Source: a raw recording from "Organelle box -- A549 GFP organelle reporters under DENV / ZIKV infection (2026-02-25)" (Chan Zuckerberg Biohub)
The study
Live A549 human lung adenocarcinoma cells, each well carrying one GFP-tagged organelle marker, were filmed in 3D every 6 h on a spinning-disk confocal in two uninfected wells, a Dengue virus well and a Zika virus well. The collection lets organelles and cell shape be compared across conditions; nobody chose this field for what it shows.

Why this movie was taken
It is an uninfected control field, well B3. Left panel: GFP-tagged NCLN, an endoplasmic reticulum marker, as the archive's maximum projection, which may not span the cells' whole depth; it is reduced in size and shown at gamma 0.7 with fixed contrast, and the brightest parts can saturate. Right panel: label-free phase of the same field, one plane, reconstructed from brightfield. There is no nuclear, membrane or infection channel. Scale 0.352 µm per pixel. Only 4 frames, at 0, 6, 12 and 18 h after the first frame, so cells can move, divide or detach unseen between frames. No bleaching, drift or focus correction was added. Fields of one well may overlap and are not independent replicates.

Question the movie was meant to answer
Without virus, what do the NCLN signal, cell shape, cell number and cell arrangement do over 18 h, as a baseline for the infected wells?

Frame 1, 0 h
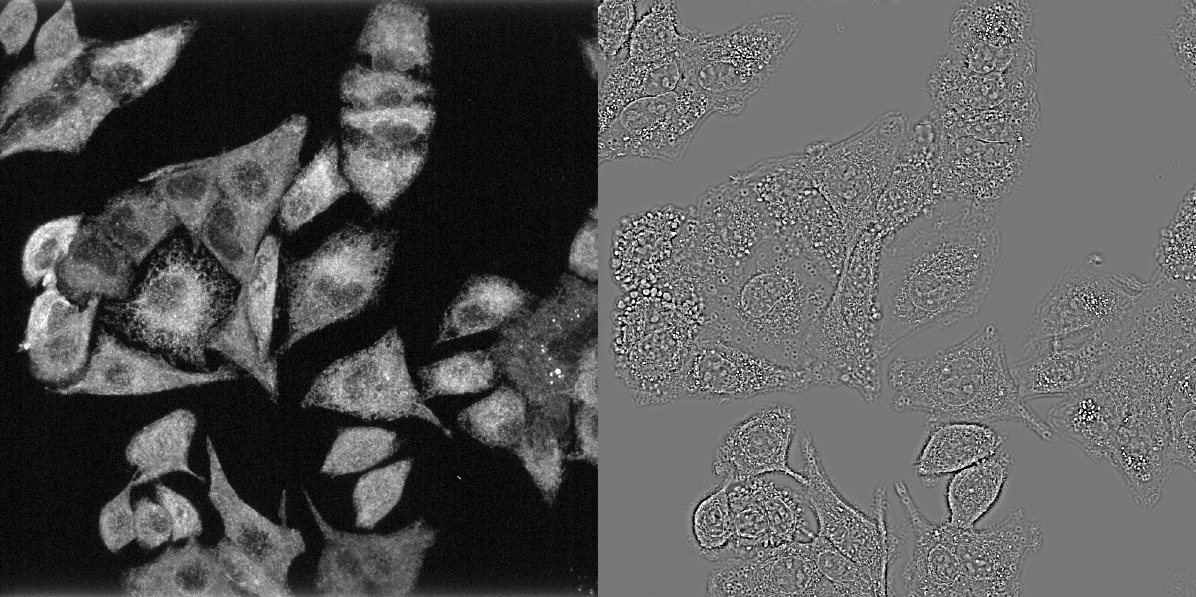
These are A549 cells, a lung adenocarcinoma line that grows as adherent, motile epithelial islands and divides roughly once a day in good culture. Nicalin (NCLN) is an ER membrane protein; other work places it with NOMO and TMEM147 in the translocon machinery that helps multipass proteins insert into the membrane. The tag therefore reports where ER membrane lies, not how much protein the ER is making. Dengue and Zika viruses build their replication sites from this membrane, so the control asks how ER, shape and cell number vary without them.

The culture is subconfluent, with cells in islands separated by bare substrate they could still spread into. NCLN fills the cytoplasm and thins over most nuclei, as expected for ER. In the broad, flat cell of the central island, dense perinuclear ER loosens outward into a peripheral network. Two small, lens-shaped neighbours show an even signal with barely visible nuclei, probably because they are thicker and ER overlies the nucleus in projection; they could be recent daughters. NCLN level differs between neighbours, and one large, dim cell carries bright puncta of unknown identity. Two bright cells at the island's edge are packed with vesicles or droplets in phase, perhaps stressed. Uninfected cells are thus already heterogeneous.

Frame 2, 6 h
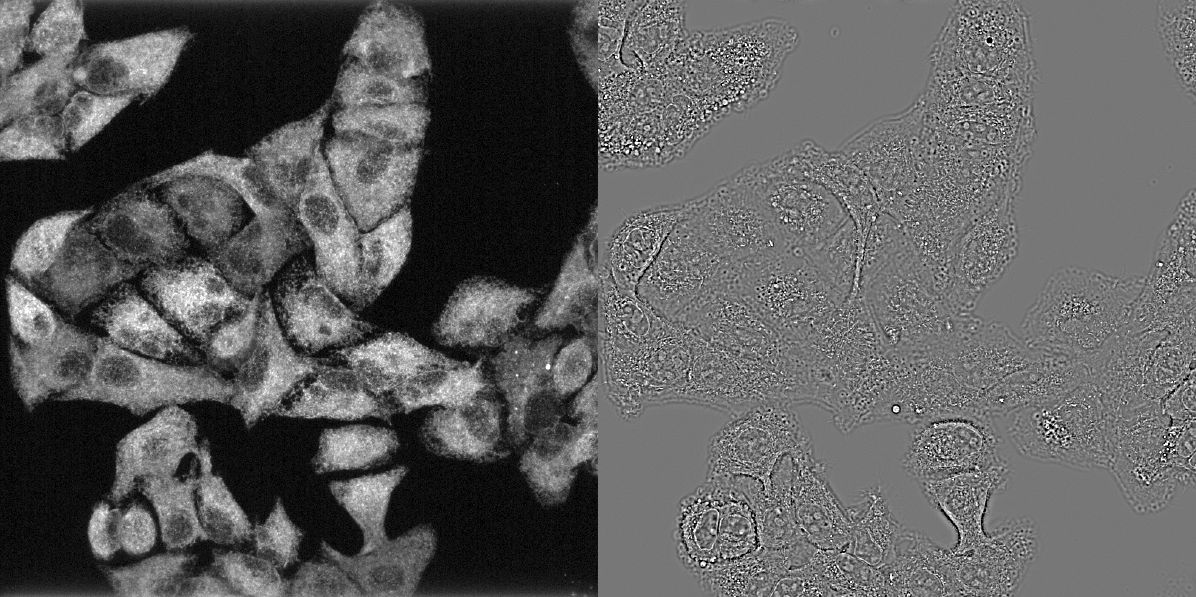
The islands are joining into one sheet as cells spread and migrate into the bare substrate; cell material in phase grows from about 63% to 67% of the field, and the area with NCLN from 47% to 56%. The column of cells and the central island, touching only through one small cell at 0 h, now share a broad junction, and cells bridge the former gap to the neighbouring island. Dark NCLN seams remain between many cells where phase shows continuous cell material, so these are probably thin, ER-poor margins rather than gaps.

Division probably adds cells too: where the broad, reticular-ER cell lay, two smaller cells carry the same texture, and several replace the triangular cell nearby. With 6 h unseen, migration could also explain this. In the lower cluster, two compact cells with clear nuclei lie pressed together inside a vesicle-rimmed outline. A similar vesicle-rimmed pair was there at 0 h, so these may be the same cells rather than new daughters.

The lens-shaped pair stays compact, but one cell's ER now extends down a tapering neck to the lower neighbour it already touched in phase. The vesicle-packed edge has become much less granular, although its upper cell stays compact, and coarse granularity falls across most of the field. That weakens my suggestion of lasting stress, though a focus change could contribute. NCLN shows no field-wide collapse or clumping, so large rearrangements of shape and contacts occur without virus.

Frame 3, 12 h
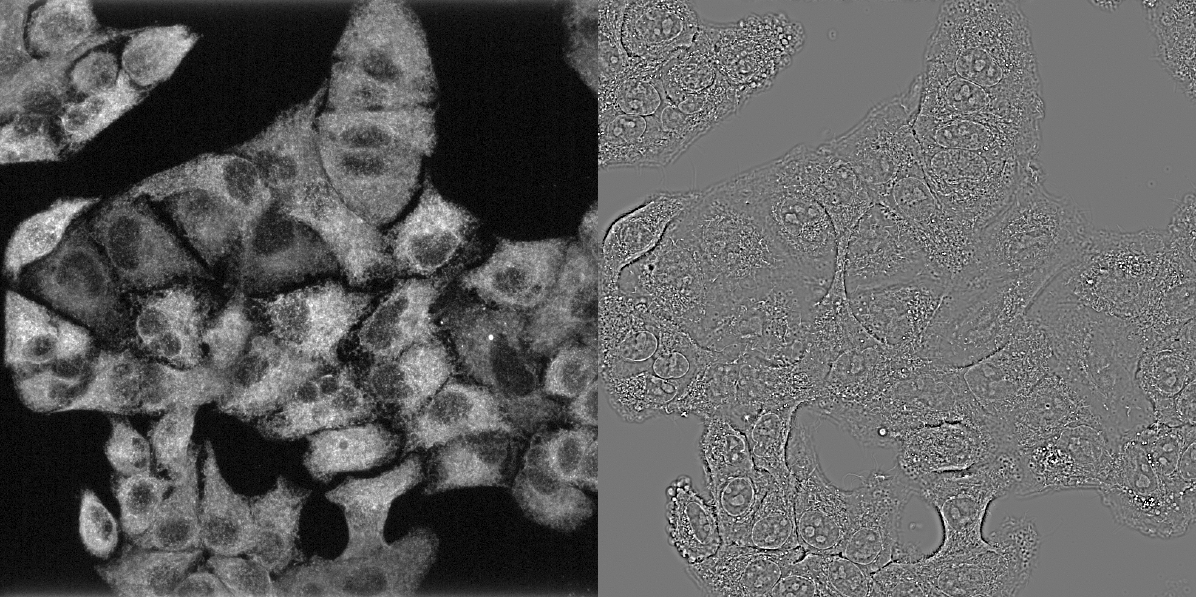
The epithelium is closing its remaining gaps, with cell material in phase now over about 76% of the field: cells from the central sheet and the right-hand island have spread into the wedge between them, and phase shows nearly continuous cell material there. A cell probably from the base of the upper column has moved out into this gap and flattened, exposing an NCLN-poor nucleus with a bright rim, as expected because the nuclear envelope is continuous with the ER. Below, cells bridge to the lower cluster, and smooth concave free edges suggest contractile tension, probably actomyosin.

More small cells and nuclei crowd the lower cluster, consistent with division. Its vesicle-rimmed pair is no longer together; a spindle-shaped cell with a blebbed edge lies nearby, but its lineage is uncertain.

The upper lens-shaped cell remains compact after 12 h, weakening my recent-daughter suggestion. The dim cell keeps its largest punctum but has lost most of the others: at least nine stood out at 0 h, four at 6 h and two now, so they may be cleared, merge or move out of the projection. Neighbouring NCLN levels still differ, so that heterogeneity is persistent. One central cell has several rounded NCLN-poor areas, perhaps nuclear lobes or vacuoles.

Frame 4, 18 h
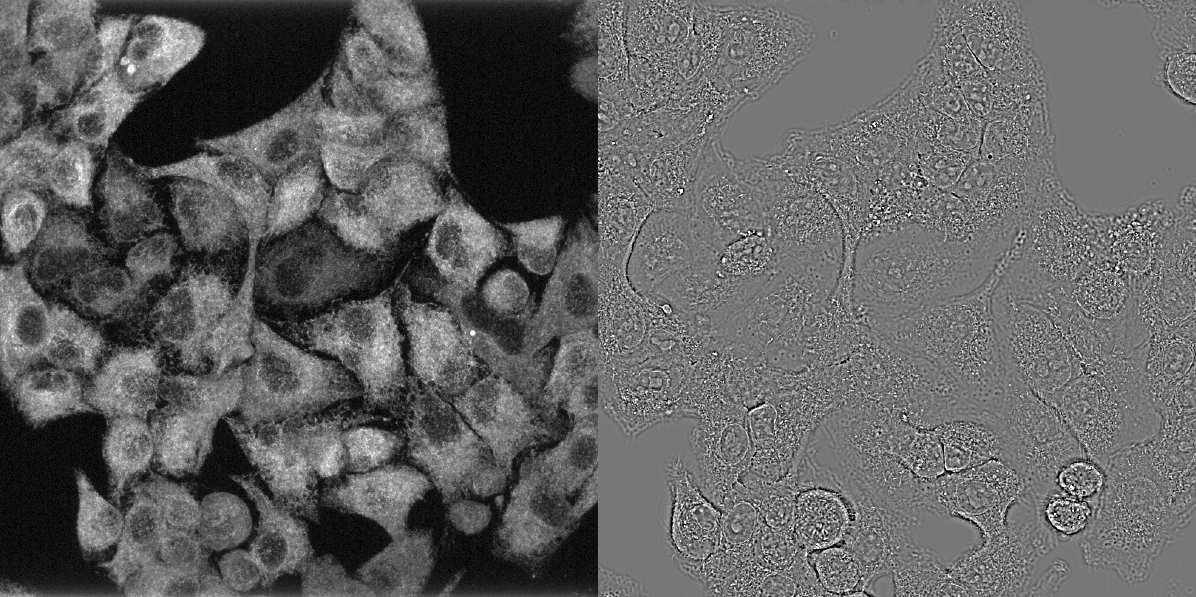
Division is now the clearest source of new cells, while migration keeps closing the sheet, which covers about 83% of the field in phase; identifiable cells number about 65, against about 40 at 0 h. Near the lower right edge, two small rounded cells touch as a phase-bright doublet, and each has its own compact NCLN body of similar, even brightness without an obvious nuclear void. This fits sisters just after cytokinesis, though a granular cell lay nearby at 12 h and dying cells can also round up. Just left of them, two compact cells with a sharp border lie where one compact cell was, so they are probably its daughters. In the lower cluster, a large sphere shows no nuclear void and carries curved NCLN bands. It is probably mitotic; in other cells the ER is packed around a membrane-poor spindle zone (PMC9066052), but no chromosome marker confirms this.

The upper-left island has joined the central sheet along a concave, probably tensioned edge. A narrow strand between dim neighbours, already visible in phase in the earlier frames, now stands out in NCLN as a thin ER-containing bridge, perhaps part of a stretched or squeezed cell. The dim cell keeps only one bright punctum, and NCLN levels still vary. Rounding, crowding and local ER rearrangement therefore belong to the uninfected baseline and cannot alone indicate infection.

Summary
Uninfected A549 cells combined spreading, migration and probable division to turn separate islands into a nearly continuous sheet, while each cell kept an ER network marked by NCLN. At 0 h, bare substrate divided islands that touched only through a few thin contacts, and cells already differed in shape, NCLN level and granularity. By 6 h, the upper column and central island shared a broad junction, cells bridged toward the right-hand island, and coarse granularity had fallen. By 12 h, that wedge was largely filled and the sheet reached the lower cluster; smooth concave edges suggest contractile tension. By 18 h, the upper-left island had also joined, though bare areas remained. Cell material in phase covered about 63, 67, 76 and 83% of the field in turn. Small paired cells, crowded nuclei and a large sphere without a nuclear void suggest proliferation. Both members of the lower-right phase-bright doublet have a matching compact NCLN body, which fits sister cells without proving it. ER stayed mostly perinuclear and reticular, changing along with cell spreading and rounding.

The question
The movie answers partly. Without virus, NCLN showed no field-wide collapse or clumping, but persistent cell-to-cell differences (all frames). Cells spread, stretched and rounded; islands joined progressively (6, 12 and 18 h). An approximate count by eye rises from about 40 cells at 0 h to about 65 at 18 h, probably mostly through division, but overlapping cells make it uncertain and cells could also cross the field edge. No cell is seen dividing because of the 6 h intervals. The coverage gain and the fall in granularity also occur in another field of this well and in one of the second uninfected well. Projected brightness depends on thickness and saturation, so it cannot measure NCLN abundance. One field cannot define the well's variation or separate a viral effect without matched infected fields.

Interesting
1. Dim, broad cells beside brighter ones. These appear from 0 to 18 h and could reflect uneven reporter expression or simply thin cytoplasm. The contrast is clear, its cause uncertain. Integrating NCLN over the full 3D stack, with a volume dye and a second ER marker, would separate them.

2. Bright puncta dwindle in a dim right-hand cell. At least nine stand out at 0 h, four at 6 h, two at 12 h and one at 18 h, probably in the same cell; larger bright spots also appear in an upper-left cell at 18 h. They could be lysosomes holding ER fragments, tag aggregates or autofluorescence, and clearance, fusion or movement out of the projection could explain the decline. Confidence in the decline is moderate, in identity low. LysoTracker, an ER-phagy reporter and untagged cells would test this.

3. A thin strand in the central sheet. Phase shows a similar strand in all four frames, and NCLN stands out along it most clearly at 18 h. It could be a squeezed cell, a retracting tail or a stable tension-bearing contact. Confidence is low to moderate. Imaging membrane and actin every few minutes, then cutting it by laser, would distinguish them.

